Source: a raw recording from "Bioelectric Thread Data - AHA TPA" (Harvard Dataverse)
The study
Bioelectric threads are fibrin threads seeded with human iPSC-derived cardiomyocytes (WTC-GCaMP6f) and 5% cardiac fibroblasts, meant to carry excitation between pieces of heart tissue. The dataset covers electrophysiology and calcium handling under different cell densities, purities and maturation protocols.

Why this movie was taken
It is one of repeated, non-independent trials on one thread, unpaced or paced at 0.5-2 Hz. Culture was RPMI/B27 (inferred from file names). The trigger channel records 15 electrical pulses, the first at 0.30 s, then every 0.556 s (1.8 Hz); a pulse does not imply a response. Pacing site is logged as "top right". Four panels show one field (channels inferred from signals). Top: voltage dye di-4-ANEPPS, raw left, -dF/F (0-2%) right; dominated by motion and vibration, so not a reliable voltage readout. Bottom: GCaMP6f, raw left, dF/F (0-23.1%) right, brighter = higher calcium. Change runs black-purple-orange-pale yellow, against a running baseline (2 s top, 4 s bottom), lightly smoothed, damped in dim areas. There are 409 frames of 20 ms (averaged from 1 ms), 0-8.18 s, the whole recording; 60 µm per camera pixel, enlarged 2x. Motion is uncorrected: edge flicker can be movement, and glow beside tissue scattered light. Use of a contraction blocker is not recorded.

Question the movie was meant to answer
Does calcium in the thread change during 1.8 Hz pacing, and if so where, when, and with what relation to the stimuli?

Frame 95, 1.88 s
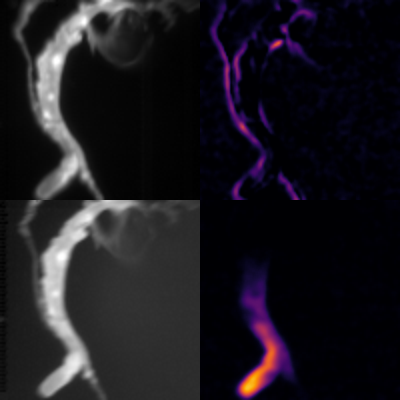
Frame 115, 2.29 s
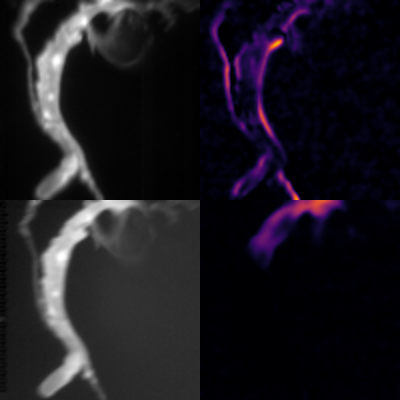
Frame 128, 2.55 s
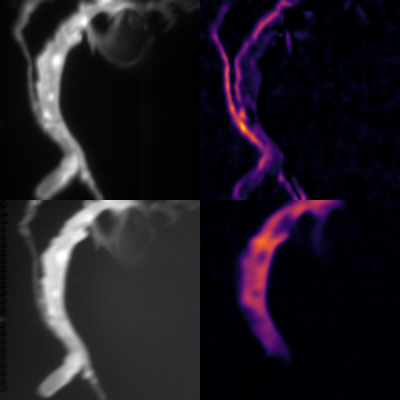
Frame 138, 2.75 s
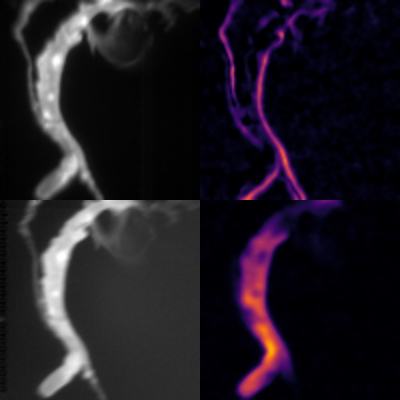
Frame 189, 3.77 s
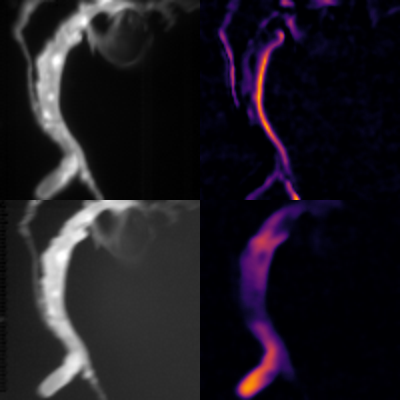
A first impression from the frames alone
The thread doubles its response, from every second pulse to every pulse, while pacing stays constant. Seen: GCaMP6f onsets at the upper end come about 1.1 s apart until 2.02 s, then at about 2.67, 3.23 and 3.71 s, one per pulse. Established: paced cardiac tissue can hold 2:1 or 1:1 at the same rate depending on history. Inference: action potentials, or recovery time in the path from the electrode, shorten gradually until one pulse slips through; each fast beat then keeps action potentials short and holds 1:1. The switch was not imposed by the recorded pulse train, so it may expose bistability in an engineered conduction thread.

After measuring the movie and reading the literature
Heart-cell thread switches from half to full following
At a fixed pacing rate, the imaged end of a lab-grown heart-cell thread switched from answering every second pulse to every pulse in two of three trials on one thread, and both times one early beat failed partway along before the far end followed.

The tests that would decide the cause cannot be run here: no rate ramp, no usable voltage, no stimulus amplitude, unknown pacing time. What follows is therefore a confirmed event with an inferred cause, on one thread.

Seen: in raw GCaMP fluorescence of movie 020, the upper end answers 2 of the first 4 pulses and then 10 of 10 from pulse 5 to 14, while pulses stay 0.556 s apart. These are travelling waves, with no repeated frames or illumination step; 20 ms averaging cannot make or hide them. The title is too wide, because only the upper end doubles at first: the third fast beat dies 1.62 mm along, and the far thread follows every pulse only from pulse 8.

The switch is present in 2 of 6 movies, 2 of 3 at 1.8 Hz. Movie 021 repeats it later, from pulse 9, with the third fast beat again lost at 1.62 mm. Movie 019 is already 1:1 at the top and has one distal failure. At 1.75 Hz the far thread fails three times before following; at 2 Hz it stays 2:1. All six failures lie at 1.62-1.80 mm. Unpaced, the thread fires once in 8 s from mid-thread, so a spontaneous rhythm does not explain the slow beats. Back-extrapolated latencies show that pacing preceded recording.

Inferred: recovery after each beat sets the rhythm. The first extra beats arrive late (half-rise 289 and 278 ms after their pulses, against about 140 ms in 2:1) and travel slowly. When entrance latency then falls to 200 ms, the next beat comes 478 ms after its predecessor (477 ms in 021) and fails.

The reader's gradual shortening before the switch has weak support. Calcium transients shorten by about 2 ms per beat in 6 of 7 regions of 021, over three beats, and in all seven of the 2 Hz trial, which never switches. One region goes the other way, calcium is not voltage, 020 itself cannot be tested, and latency in 2:1 rises slightly, which simple recovery does not predict. The large shortening follows the switch. The 2:1 block is outside the view: none of 14 unanswered pulses leaves a response at the imaged upper end.

Bistability is not demonstrated: there is one direction of change and no return. A stimulus raised by the operator, or an effect of light, remains possible.

The record does not mention the event and the paper was not found. History-dependent 1:1/2:1 rhythms are known, as summarised in PMC5832261. What is left is a new instance in an engineered human thread; a short recording may misjudge the rate such a thread can follow.

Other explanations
1. True bistability (coexisting 2:1 and 1:1). For: abrupt switch; 1:1 then held for the rest of 2 of 2 files. Against: 0 returns to 2:1 seen, no ramp, and one-state adaptation suffices. About 20% that it contributes; untested.
2. Change of stimulus strength or electrode contact. For: amplitude is not recorded and the block is at or beyond the field edge; a stronger pulse could capture incompletely recovered tissue. Against: nearly identical beat-by-beat sequences in 020 and 021 at different file times (2.5, 4.75 s). That rules against chance contact, but not against an operator raising output in both. About 18%.
3. Light, dye or heating effect that starts with recording. For: 2 of 2 switches come seconds after recording began. Against: 019 and 013 are 1:1 at the top from the first frames; 024 never switches. About 10%.
4. Spontaneous 1.1 s rhythm later captured. Against: unpaced movie 003 has one beat in 8 s starting mid-thread; latencies lock to pulses; the 2 Hz trial beats at 1.002 s. Under 3%.
5. Pacing started at the first recorded pulse. Against: back-extrapolated latencies. Under 3%.
6. Motion, display, averaging or splice artefact. Against: travelling fronts in raw fluorescence, no repeated frames, same method gives stable 2:1 and 1:1 elsewhere. Under 1%.

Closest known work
Nearest opened: PMC5832261 (Zaniboni 2018; passages), simulation of one human ventricular action potential. Its introduction says hysteresis in steady rhythm changes between 1:1, 2:1 and 2:2 was shown before, citing Hall, Bahar & Gauthier 1999 and Yehia et al 1999 ("Hysteresis and bistability in the direct transition from 1:1 to 2:1 rhythm in periodically driven single ventricular cells"). Same: history-dependent 1:1/2:1 and rate memory. Different: no tissue, no switch at constant rate, no failing beat along a thread. The two 1999 papers were not opened.
PMC4585316 (passages opened): cultured strands with stem cell-derived (murine embryonic) cardiomyocytes; slow heterogeneous conduction, refractory period measured; conduction block explicitly not observed. Different: no 2:1 or switch.
PMC3428352 gave no match for 2:1, 1:1 or bistability. PMC10850789 gave only an unrelated "captured".
PMC5003011 (search summary only): mesenchymal-cell fibrin sutures in infarcted rat heart; similar material, no pacing response.
Left as new: the switch and the fixed-site failing beat in an engineered human thread, as a new instance only.

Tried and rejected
- Voltage panel as a duration readout: not used (motion dominated, per the record).
- Durations against one global baseline: no clear trend at 20 ms steps; the interpolated trend could be biased by baseline drift. Redone with each beat's own baseline: smaller trend, one ROI opposite.
- Fixed-level durations after the switch in a check are invalid, because beats no longer decay to the level; ignored.
- Search for a local response to unanswered pulses: none in top or edge ROIs in 14 of 14; the dim right strip is uninformative.
- Spontaneous rhythm and pacing-onset explanations: rejected.
- Bistability searches returned unrelated work; an eleventh search was refused. 002 was not opened (limit of five).

